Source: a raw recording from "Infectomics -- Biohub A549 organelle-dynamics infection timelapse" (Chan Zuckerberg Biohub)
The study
Live A549 human lung adenocarcinoma cells carrying fluorescent reporters were filmed in 3D on Mantis, a combined label-free and light-sheet microscope, under three conditions: uninfected (no virus or vehicle), dengue virus at MOI 5 and Zika virus at MOI 5. Each condition is one well with 81 fields.

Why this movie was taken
It is one of many fields collected to record cell and organelle dynamics during infection; it was not chosen for what it shows and may be uneventful. This field is from the Zika well, B4. Left panel: fluorescence, green = CAAX-mScarlet (plasma membrane), magenta = H2B-IFP (nucleus). Right panel: label-free phase of the same field, one plane. No channel reports which cells are infected. There are 11 frames, 120 min apart, from 5 to 25 h after infection (taking the archive's hours post perturbation as the first frame); 0.260 µm per pixel. Fluorescence is a projection that may not span the cells' whole depth, shown with gamma 0.7 and fixed contrast; the brightest parts can saturate. Bleaching, drift and focus were not corrected. Fields of one well can overlap, so they are not independent replicates.

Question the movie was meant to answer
In a Zika-exposed well, do the cells' shape, membrane, nuclei, number or phase texture change between 5 and 25 h, and if so, when and in which cells?

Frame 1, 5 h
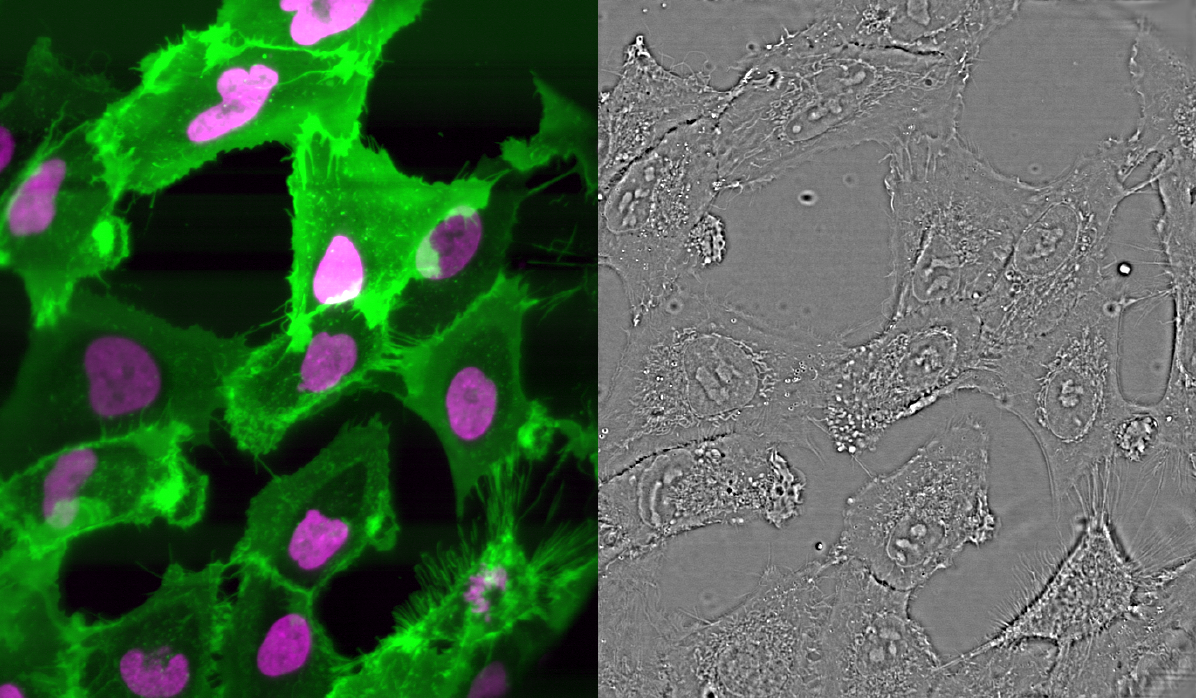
These A549 cells are lung adenocarcinoma epithelial cells growing as a loose, subconfluent sheet. CAAX-mScarlet, anchored by its lipid tail, marks the inner face of the plasma membrane, and H2B-IFP marks chromatin. From other work, Zika enters by endocytosis, translates its RNA genome at the ER and remodels ER membranes into replication sites; in astrocytoma cells a compact viroplasm beside the nucleus was seen in 23% of infected cells at 12 h and 79% at 24 h (PMC8699624). Rounding and death usually come later. At MOI 5 most cells could be infected, but nothing here identifies which, so the movie tests only for a visible cellular response.

At 5 h the population looks largely healthy and adherent. Most cells are spread, with smooth interphase nuclei, clear nucleoli and granular perinuclear cytoplasm in phase. Fine filopodia and retraction fibres fringe their edges, and several carry ruffled, membrane-rich clumps at one margin, probably active protrusions. Lobed nuclei and uneven reporter levels fit the normal variability of this line. The pale caps on some nuclei are probably a bright neighbour's membrane overlapping in projection.

One cell differs: the narrow, dense cell at lower right is most likely in prometaphase. Its H2B has broken up into condensed, rod-like clumps in a curved group about 15 µm long, and it has drawn in while many long retraction fibres keep its old attachments.

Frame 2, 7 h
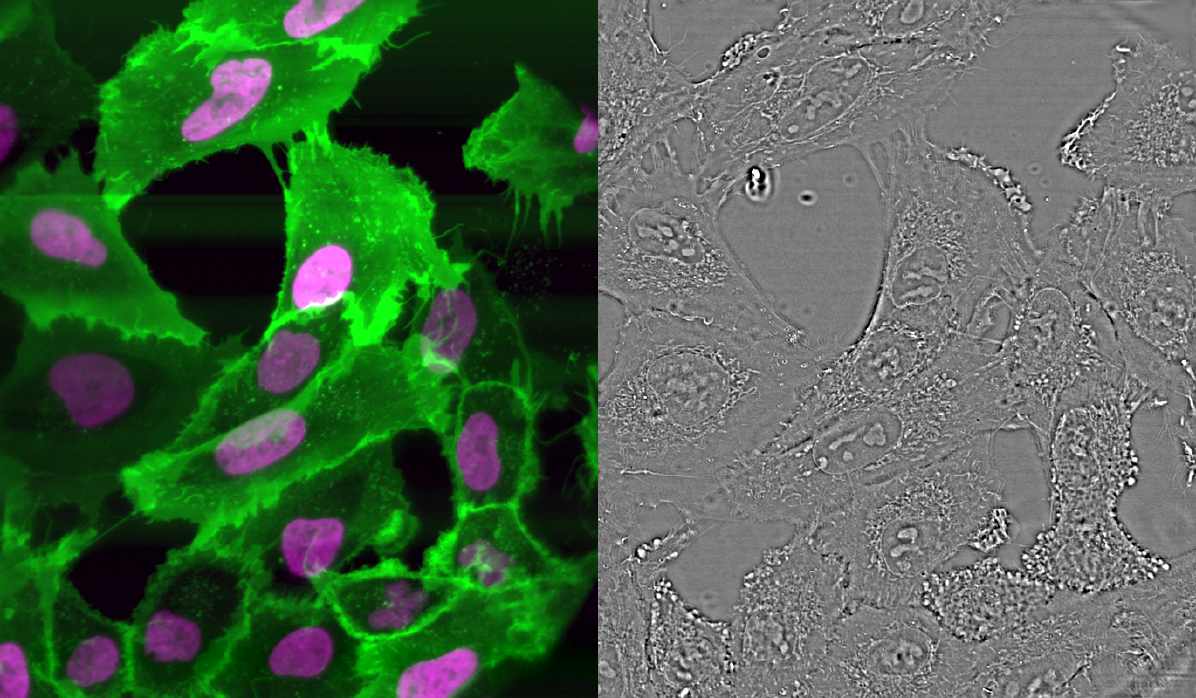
The cells mainly crawl and rearrange over these two hours, with no population-wide damage. The cell at lower left, which had a ruffled margin, appears to have crawled some 50 µm toward that ruffle and now lies stretched along its neighbours. This supports reading the clump as an active leading edge. The pale membrane signal over part of its nucleus suggests overlap with the adjacent cell. At upper left, another cell has spread a broad lamella into the gap.

The dense prometaphase cell at lower right has apparently divided. In its place lie two adjoining compact cells with a CAAX-rich border between them and beaded edges. Their dim, deeply lobed nuclei match in area, about 100 µm² each or half a typical nucleus here, and carry almost equal H2B, as expected of daughters re-forming nuclei from clustered chromosomes. Anaphase and cytokinesis fell between frames. The cell above them has narrowed and gained a beaded margin, probably through contraction or partial detachment. Large vacuoles are not evident, and this local change cannot be assigned to Zika.

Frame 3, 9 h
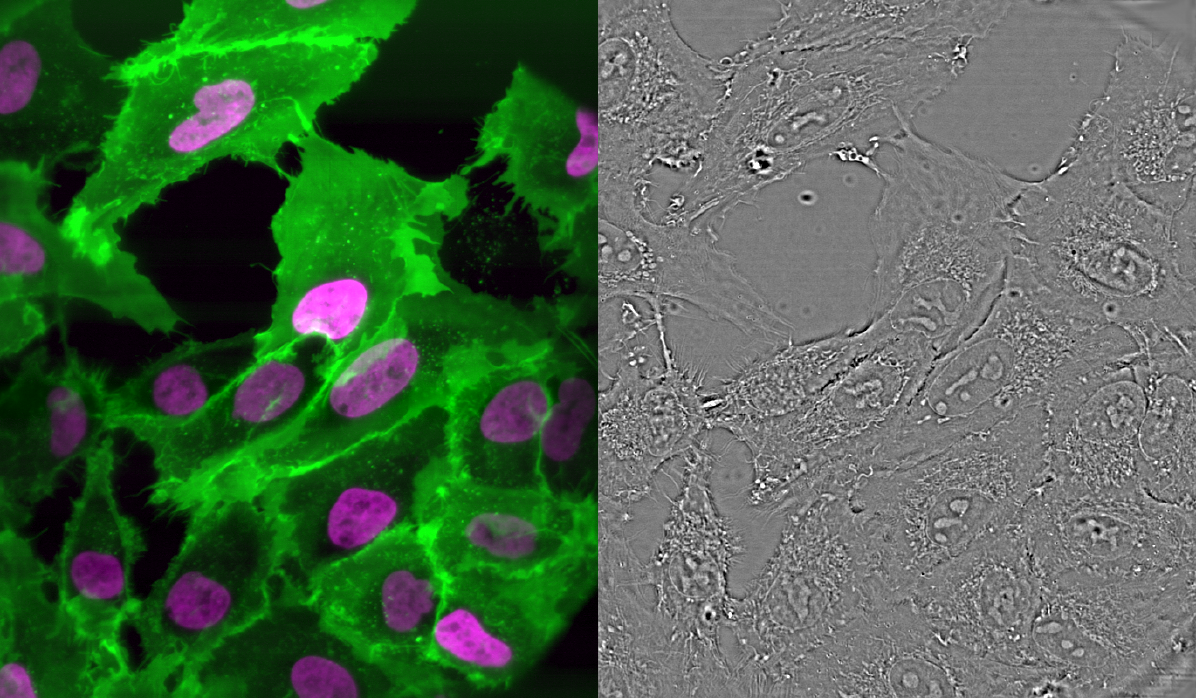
The cells keep dividing and spreading, with no shared sign of injury. The two compact cells at lower right have flattened, lost their beaded edges and regained defined nucleoli. Their H2B is now in fuller nuclei, one still lobed, which strengthens the reading of daughters rebuilding nuclei and adhesions after mitosis. The contracted cell above them has apparently re-spread too, so its narrowing was reversible.

A second division probably occurred at the left: where one large, dim nucleus lay, two nuclei of roughly half its area now sit on either side, in granular cells meeting at a narrow, phase-dense junction that may be a midbody remnant. Mitosis itself fell between frames.

Beside them, the stretched migrating cell's nucleus has moved about 34 µm up and right, while its opposite end stays anchored by retraction fibres. Any infected cells here show no obvious block to division or motility, and large vacuoles remain absent.

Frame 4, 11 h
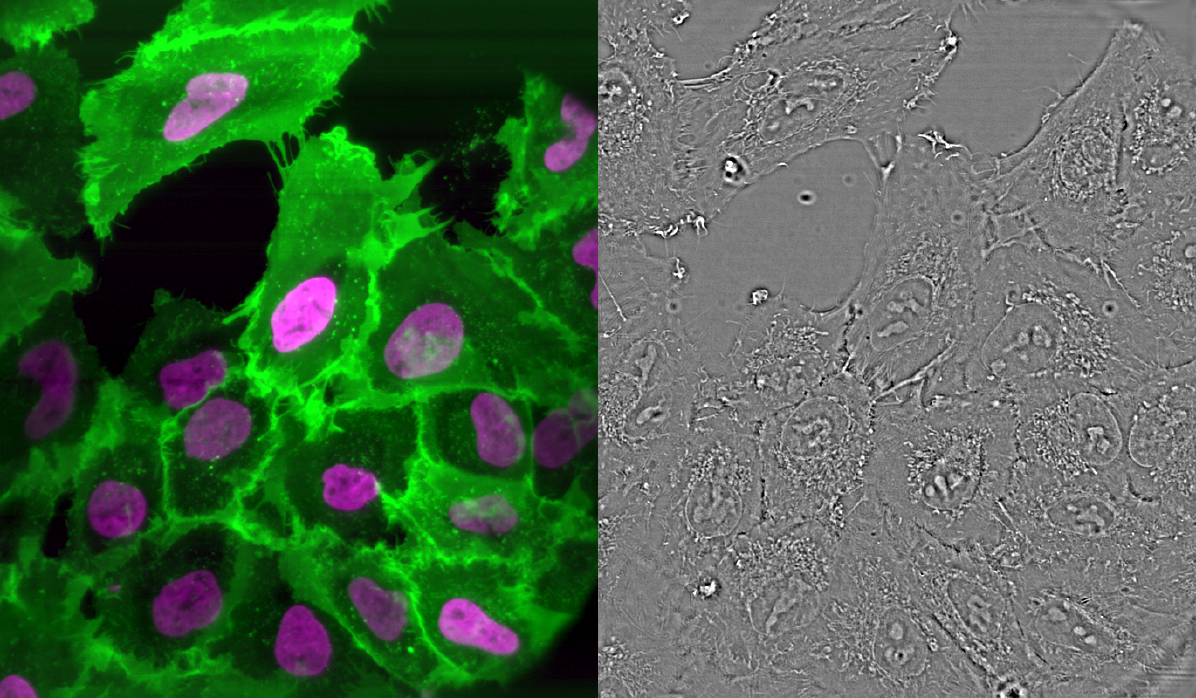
The lower part of this population is knitting into a nearly continuous sheet as cells crawl into the spaces between them. The lower-left gap has almost closed, and the narrow cell beside it has moved about 18 µm upward and broadened. Neighbours now meet along continuous CAAX-rich borders, probably contacts with stacked or ruffled membranes, though CAAX does not report junction proteins.

The stretched migrating cell has released its trailing end: the long tail is gone, its nucleus has advanced another 16 µm or so, and neighbours occupy the vacated strip. This completes the protrude, pull and detach cycle begun earlier. At upper left, the spread cell has extended a broad, fringed lamella.

Below the vacated strip, one nucleus has become smaller and knobbly, with granular cytoplasm close around it. Crowding or contraction could deform it; early chromatin condensation is possible, but its nucleoli remain distinct and the cell is still attached. No shared injury or large vacuoles appear by 11 h.

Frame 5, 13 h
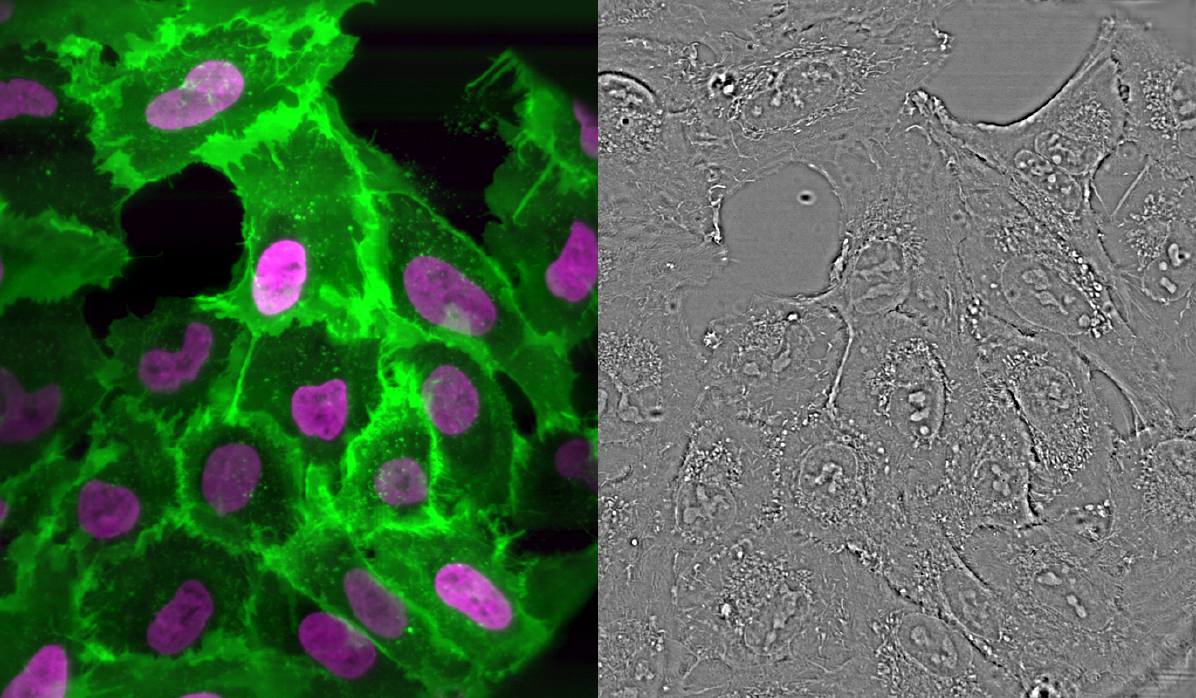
The cells keep closing ranks by crawling and spreading. The bright central cell, linked to the upper-left cell by thin fibres at 11 h, now meets it along a broad membrane-rich contact. With the left-hand neighbour extending a lamella, this has shrunk the central gap by roughly half. Closure is not uniform: as the lower-right cells shift leftward, one by about 23 µm, a small slit opens behind them, probably where pulling outpaced spreading.

The cell with the small, knobbly nucleus has apparently moved about 21 µm upward. Its nucleus is now smoother and heart-shaped with distinct nucleoli, which favours reversible squeezing over early chromatin condensation.

At upper right, phase reveals a cell with almost no reporter signal where fluorescence looks empty. It has narrowed behind a concave, high-contrast edge, suggesting contraction under tension, though early retraction is possible. CAAX puncta, probably endocytic vesicles, are not specific to infection. No shared injury or large vacuoles appear by 13 h.

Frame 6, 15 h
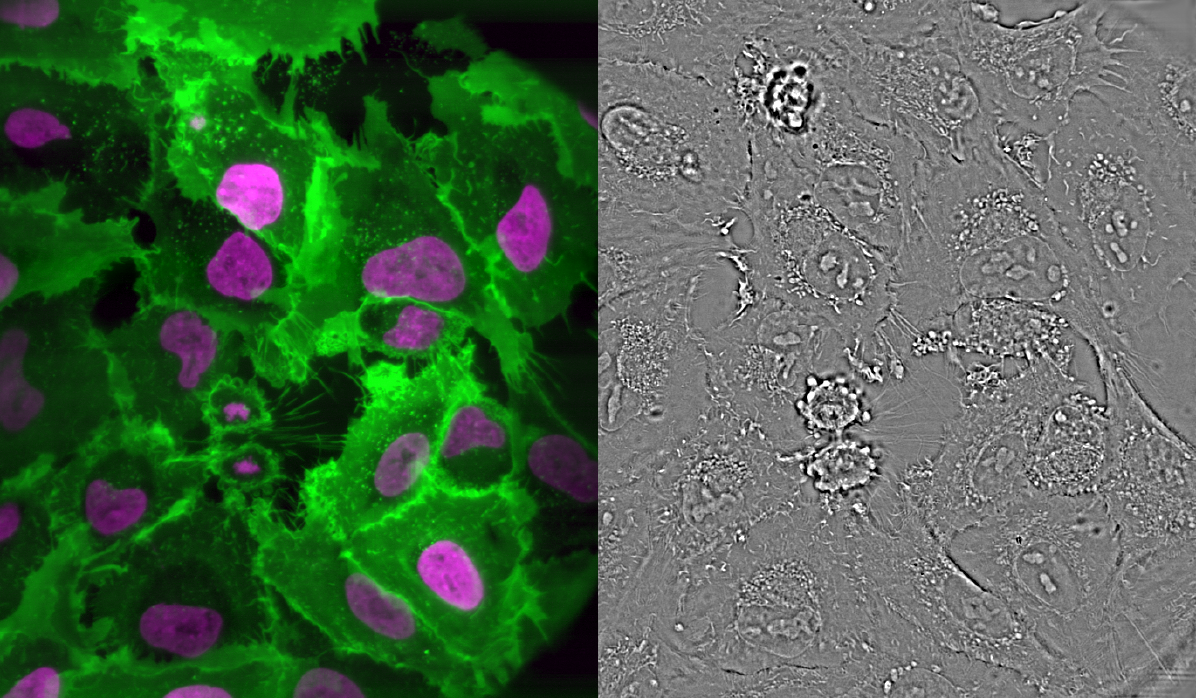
The movie now catches a division directly. Two small rounded cells lie side by side in the lower centre, each with a compact, bar-like H2B mass, the pair about 15 µm apart. These are probably sisters in late anaphase or telophase, from the cell whose smooth round nucleus lay nearby at 13 h. Their blebbed cortex fits the contractility of cytokinesis; apoptosis can also bleb and condense chromatin, but matched, paired masses favour division.

A second division probably finished at right centre. Where one smooth 210 µm² nucleus lay at 13 h, two compact, granular cells with beaded edges and the same dim CAAX now carry lumpy nuclei of about 135 and 145 µm². One is bent around a round, CAAX-poor zone that looks densely granular in phase. Organelles gathered at the centrosome could fill it, and so could a Zika viroplasm, which makes adjacent nuclei concave in other cells (PMC8699624); neither is labelled here.

The bright cell and the heart-shaped-nucleus cell have crawled upward, apparently by about 24 and 43 µm, nearly filling the central gap. At upper right, reporter-poor cells now cover the bare space, weakening the retraction reading. At upper left, a refractile clump carries a tiny H2B spot where a nucleus lay. This may be the first dead cell or settled debris; the previous occupant could have crawled out of view, and neither outcome identifies Zika.

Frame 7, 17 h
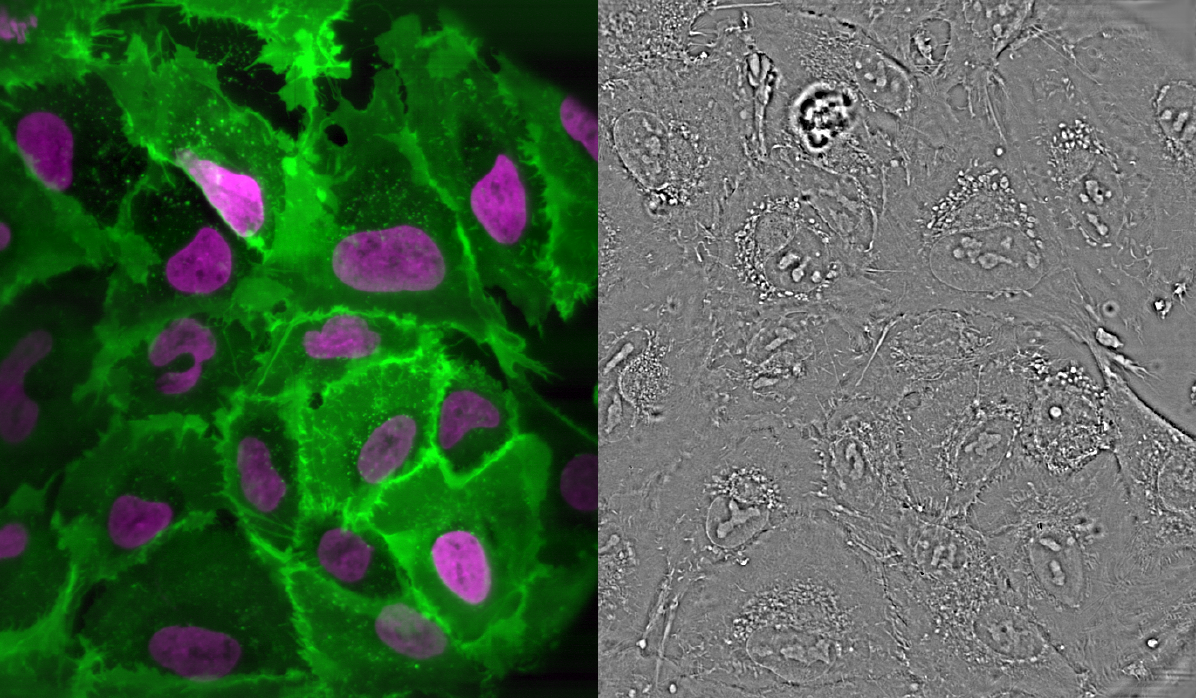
The division caught at 15 h has finished: the two small rounded cells have flattened, lost their blebs and rebuilt smooth interphase nuclei, now about 30 µm apart. This rules out apoptosis for the pair. Their spreading, with neighbours' advance, has filled the gap their retraction fibres crossed. One of the compact cells from right centre, a probable daughter of the other division, has flattened and moved about 19 µm left to join this seal, while the heart-shaped-nucleus cell stays beside the brightest one. Lamellae have nearly closed the upper gap too.

Nuclei deform as cells pack together. The brightest has become a tapered wedge along a membrane-rich edge, probably stretched or squeezed by a moving cell, while a bean-shaped one has curled into a deep C. The other compact cell keeps its bent nucleus and granular cytoplasm. In other work, Zika viroplasms distort the adjacent nucleus into a bean shape (PMC8699624), but this line's lobed nuclei make that only one possibility.

The refractile clump has shifted and compacted, with no H2B spot now visible, suggesting loose remains or debris above the sheet. Perinuclear granules look more refractile in two cells, perhaps vesicles or lipid droplets, though focus could contribute.

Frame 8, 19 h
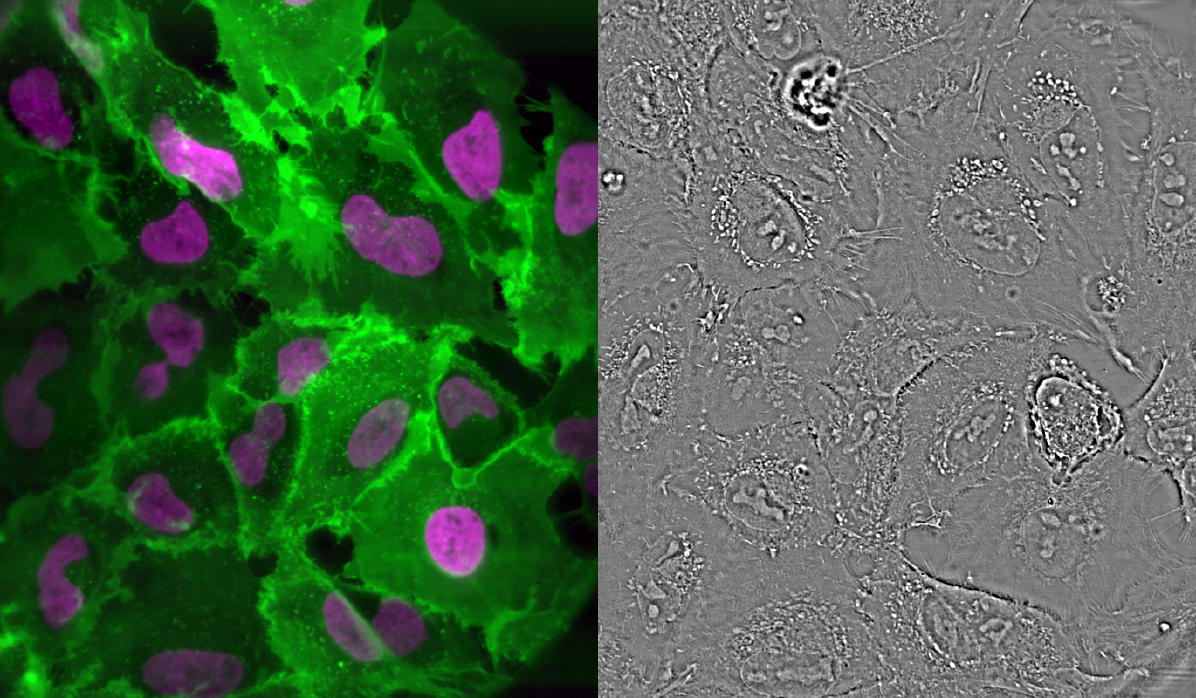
One cell at right centre has contracted further, while the rest of the sheet keeps crawling. In phase, the compact cell with the bent nucleus now has a thick, angular, high-contrast rim around both that nucleus and the granular zone it curves over, and a gap has opened above it where its beaded margin pulled in. Its H2B is dim but uncondensed and unfragmented, and the cell is still attached. Detachment or a stress response, including infection, remain possible; an earlier contracted cell re-spread.

Several nuclei have become more constricted: the large central one has gone from oblong to two-lobed, and the curled C has reopened into unequal lobes joined by a narrow neck. The nucleus of one daughter from the 15 h division has also pinched into a dumb-bell of nearly unchanged area, so it is changing shape rather than dividing. Their H2B stays smooth, so squeezing by moving cells is a likely cause, though virus-related indentation cannot be excluded.

Packing is reversible: one lower nucleus has moved about 24 µm down beside another, and a slit has opened behind it. At upper right, a ruffled neighbour has advanced to meet the central cell. Refractile perinuclear granules persist in several cells, making focus a weaker explanation.

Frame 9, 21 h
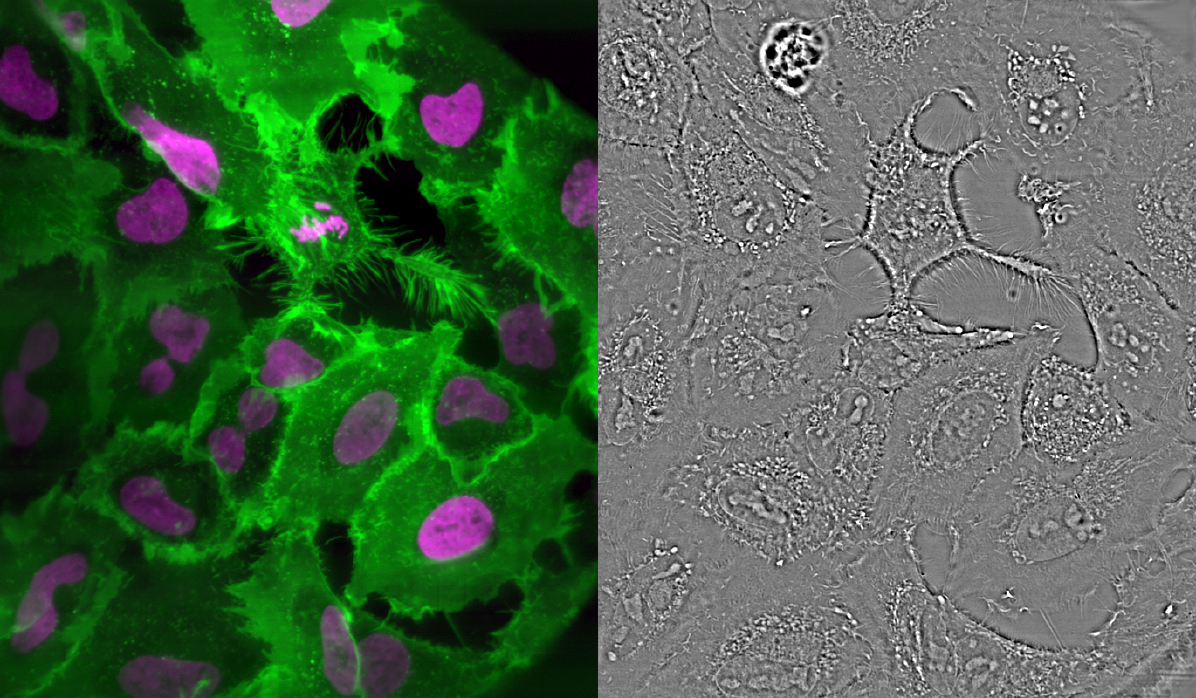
The large central cell has entered mitosis. Its two-lobed nucleus has given way to a ragged, bright bar of condensed H2B, with a small separate mass about 6 µm to one side. This is probably prometaphase or early metaphase, with a few chromosomes not yet aligned. Such delayed alignment is common in aneuploid cancer lines; Zika raises chromosome lagging and micronuclei in neural progenitors (PMC5180086), but one frame cannot show an error or delay. The earlier lobing evidently did not prevent mitotic entry.

The cell has drawn in its broad lamella, opening wide gaps, while dense retraction fibres and a feathery arm keep it tethered. These probably record old adhesions and could guide re-spreading.

The contracted cell at right has lost its thick phase rim, with its H2B still smooth, so it was neither rounding for mitosis nor dying then. It has relaxed only in part: it stays compact and granular, with its nucleus bent around the same granular zone. At upper right, another nucleus also sits in a shallow curve against a round granular zone. A neighbour's nucleus has apparently moved up about 30 µm beside the contracted cell. Below, a receding margin has opened a gap. No shared injury or large vacuoles appear.

